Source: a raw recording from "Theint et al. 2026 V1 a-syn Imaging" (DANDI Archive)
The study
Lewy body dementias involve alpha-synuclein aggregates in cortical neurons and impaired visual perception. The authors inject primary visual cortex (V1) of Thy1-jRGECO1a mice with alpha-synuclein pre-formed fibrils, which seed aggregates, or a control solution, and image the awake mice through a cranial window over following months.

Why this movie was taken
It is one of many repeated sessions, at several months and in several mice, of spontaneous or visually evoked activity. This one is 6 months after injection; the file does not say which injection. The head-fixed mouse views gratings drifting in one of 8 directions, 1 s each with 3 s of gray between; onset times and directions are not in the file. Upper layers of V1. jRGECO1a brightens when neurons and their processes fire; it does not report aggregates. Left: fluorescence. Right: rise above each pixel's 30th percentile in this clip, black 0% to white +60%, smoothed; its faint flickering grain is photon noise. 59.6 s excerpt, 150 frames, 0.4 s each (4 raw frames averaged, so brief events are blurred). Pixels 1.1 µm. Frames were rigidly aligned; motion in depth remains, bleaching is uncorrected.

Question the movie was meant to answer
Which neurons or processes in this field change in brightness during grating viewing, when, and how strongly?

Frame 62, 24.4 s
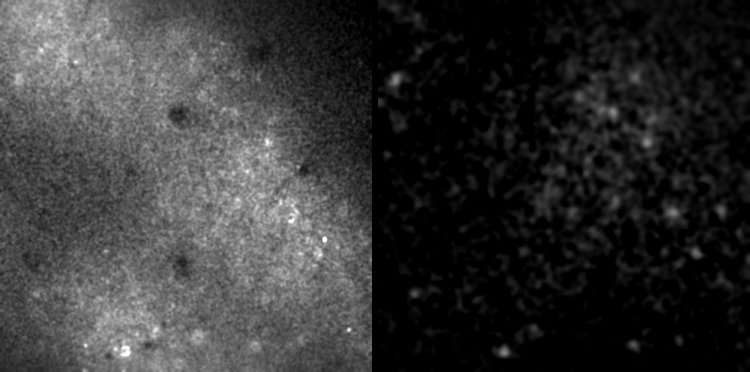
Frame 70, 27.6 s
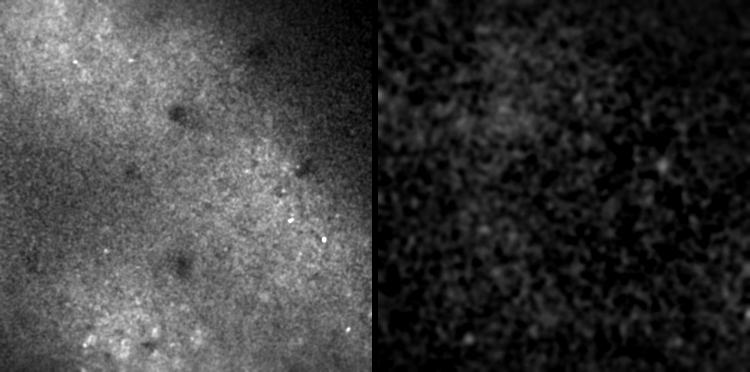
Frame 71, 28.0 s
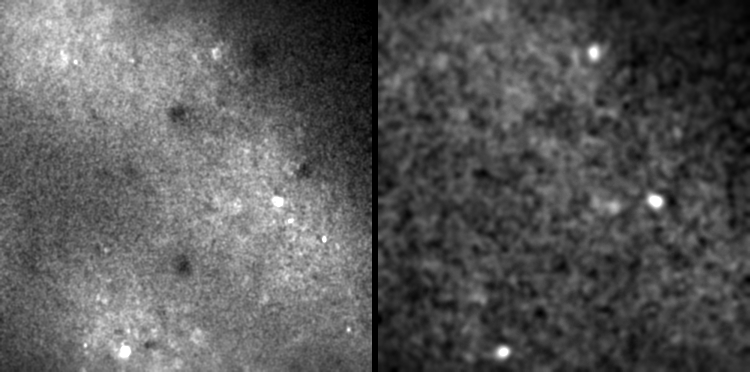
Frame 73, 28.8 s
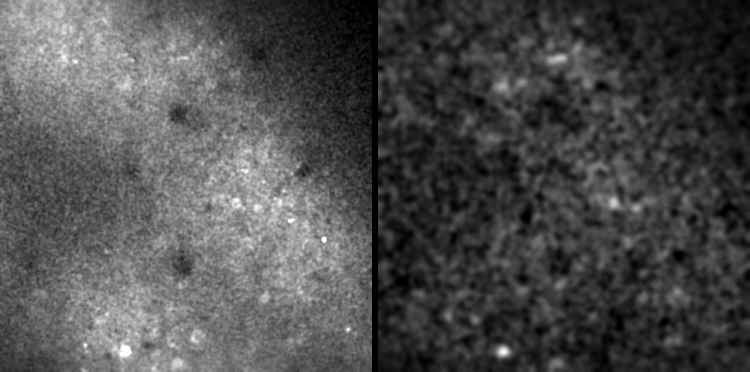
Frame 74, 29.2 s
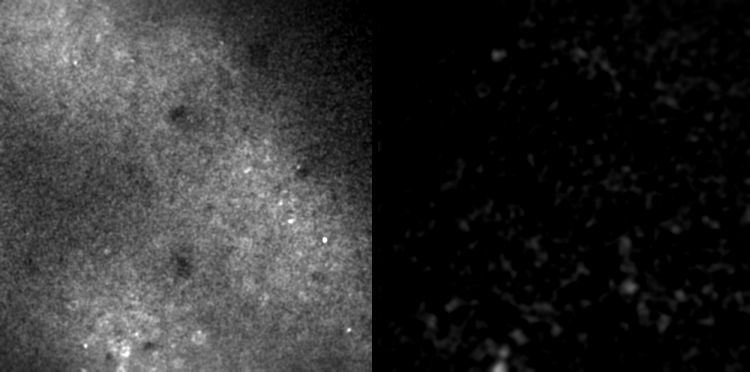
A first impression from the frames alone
The 49.2 s network event seems built from small groups that also fire separately at other times. Seen in frames: two small somata below the ring-cell group, a few cell diameters apart, rise together at 18.4 s in nearly silent tissue. Sites at the same two positions are among the strongest at 49.2 s. Other 49.2 s members also match sites active on their own earlier or later: two vertically stacked ring-group cells at 37.2 s, approximately the crescent cell at 9.2 s, and the left-central soma at 4.4 and 56.0 s. Inference: the event may be a merger of standing sub-assemblies rather than random co-firing. The notes treat it as one unstructured burst. Position matching is by eye, and chance overlap of a few active cells is possible.

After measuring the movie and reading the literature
Reused cells in a burst, no proven subgroups
All 13 brain cells counted in one burst of a mouse's visual cortex also lit up at other times in the same minute, but they did so in mixed company and no more often together than chance predicts, so fixed little teams are not shown.

The decisive tests cannot be run: stimulus directions, behaviour and a longer recording of this field are missing. The test that can be run, whether the 49.2 s set recurs in part at another moment beyond chance, came out null.

In this minute of primary visual cortex, 13 of 127 segmented sites brighten at 49.2 s, and all 13 have a transient elsewhere in the clip. The reader's position matches are mostly right: the soma at (236,253) fires only at 18.0-18.4 and 49.2-49.6 s; the stacked cells at 37.2 and 49.2; the crescent at 9.2 and 49.2; the left-central soma at 56.0 and, weakly, 4.4. The partner at 18.4 is weak (z 2.4) and fires alone at 2.0, 6.8 and 39.6.

The company does not hold. At 18.0-18.8 the strongest site is not a 49.2 member, and 3 of 10 sites active around 37.2 return at 49.2. The best overlap with another frame is what relabelling gives (family-wise p 0.23-0.42), in a test that finds 95% of planted four-cell groups repeated once. Nor is 49.2 exceptional: 43.6 and 44.4 have as many sites.

A residue remains. Members correlate outside the event at about 0.05, above activity-matched cells (p 0.002) for pairs over 60 px apart, also after removing the mean grating response. Such an excess occurs in 3 of 6 busy frames here and in at least one frame in 5 of 5 other movies. Its cause is untested; like tuning, arousal or connectivity would do. The field mean is grating-driven, with 30% of its variance at 0.25 Hz.

Several results lean the reader's way: one pair correlates 0.32 outside 49.2, though on one repeat; leading eigenvalues exceed shift surrogates, though not random cell sets, a comparison that finds only 20-27% of groups repeating once. Members recur together beyond chance in 1 of 6 busy frames here (2.4 s) and 7 of 30 elsewhere, so recurrence exists in this dataset, just not shown for this event. Groups of two or three cells, the size proposed, remain unresolved.

Processing could contribute. Averaging four raw frames turns firing within 0.4 s into coincidence; a 60 s excerpt gives each group one chance to repeat; the 30th-percentile display hides weak activity, but the counts use the fluorescence panel; one plane can superimpose cells; template match is low at 37.2.

Sharing of V1 cells among population events is known from longer recordings (PMC8376248; PMC11015011). The source paper could not be opened. Nothing established here is new.

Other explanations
1. Standing sub-assemblies merging at 49.2: about 10%. For: the pair above (circular p 0.006, hand-picked); (269,118), (269,142), (340,249) are jointly up only around 37.2 and 49.2 (triplet chosen after looking). Against: pair correlation falls to 0.12-0.21 without 18.4, so it rests on one repeat; 6.5% of other frames have the partner as high; both smaller groups include non-members; overlap at chance.
2. Shared grating direction: not exclusive; about 40% as the cause of the weak correlation inside the best explanation. For: 0.25 Hz carries 30% of field-mean variance; 9.2, 37.2, 49.2 share 1.2 s of the 4 s cycle. The trials at 36 and 56 are the most similar to the 49.2 trial, but only r 0.17-0.18 and 0.12-0.16. Against: 18.4 has another phase; directions unknown.
3. Depth motion or neuropil: about 8%. Against: local subtraction, ordinary focus index at 47 and 124, correlation kept >60 px apart. For: low template match at 37.2.
4. Different cells at the same pixels: about 10% for any one match; one plane at low signal cannot exclude it.

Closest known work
Nearest: PMC8376248 (opened by passages): awake mouse V1 layer 2/3, ensembles by circular-shift surrogates, spontaneous and evoked; less than 20% of neurons belong to more than one stable ensemble, others join or leave. Same: cells partly reused between population events. Differs: repeated 5 min sessions over weeks, GCaMP6s example; no claim (in the passages read) that one event merges smaller ones.
PMC11015011 (opened by passages): V1, about 54% of onsemble neurons shared with other onsembles. Same: sharing across stimulus-driven groups. Differs: known stimulus, volumetric.
PMC8643497 (opened by passages): striatal fibrils, somatosensory cortex; pairwise correlation raised during whisking, not at rest. Differs: area and task; injection unknown here.
PMC6262979 (abstract only): assembly detection in calcium data is hard to do reliably.
Left as new: nothing that this clip establishes.

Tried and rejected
Frame overlap with family-wise relabelling: null for 49.2. Event coincidence under three nulls: no consistent excess. Eigenvalue structure: above shifts, not above random cell sets, weak power. First eigenvalue exceeds random sets in 1 of 6 main and 13 of 30 other frames, which reads as a common factor, not subgroups; with stimulus phase removed 0 of 6 and 8 of 30. Trial similarity: no strong repeat of the 49.2 trial. Field matching to the 1- and 5-month movies: none. Population-regressed tests use a mean without the members, which favours members; unregressed values are relied on. A check crashed; its 49.2 member list is wrong and replaced by a check.

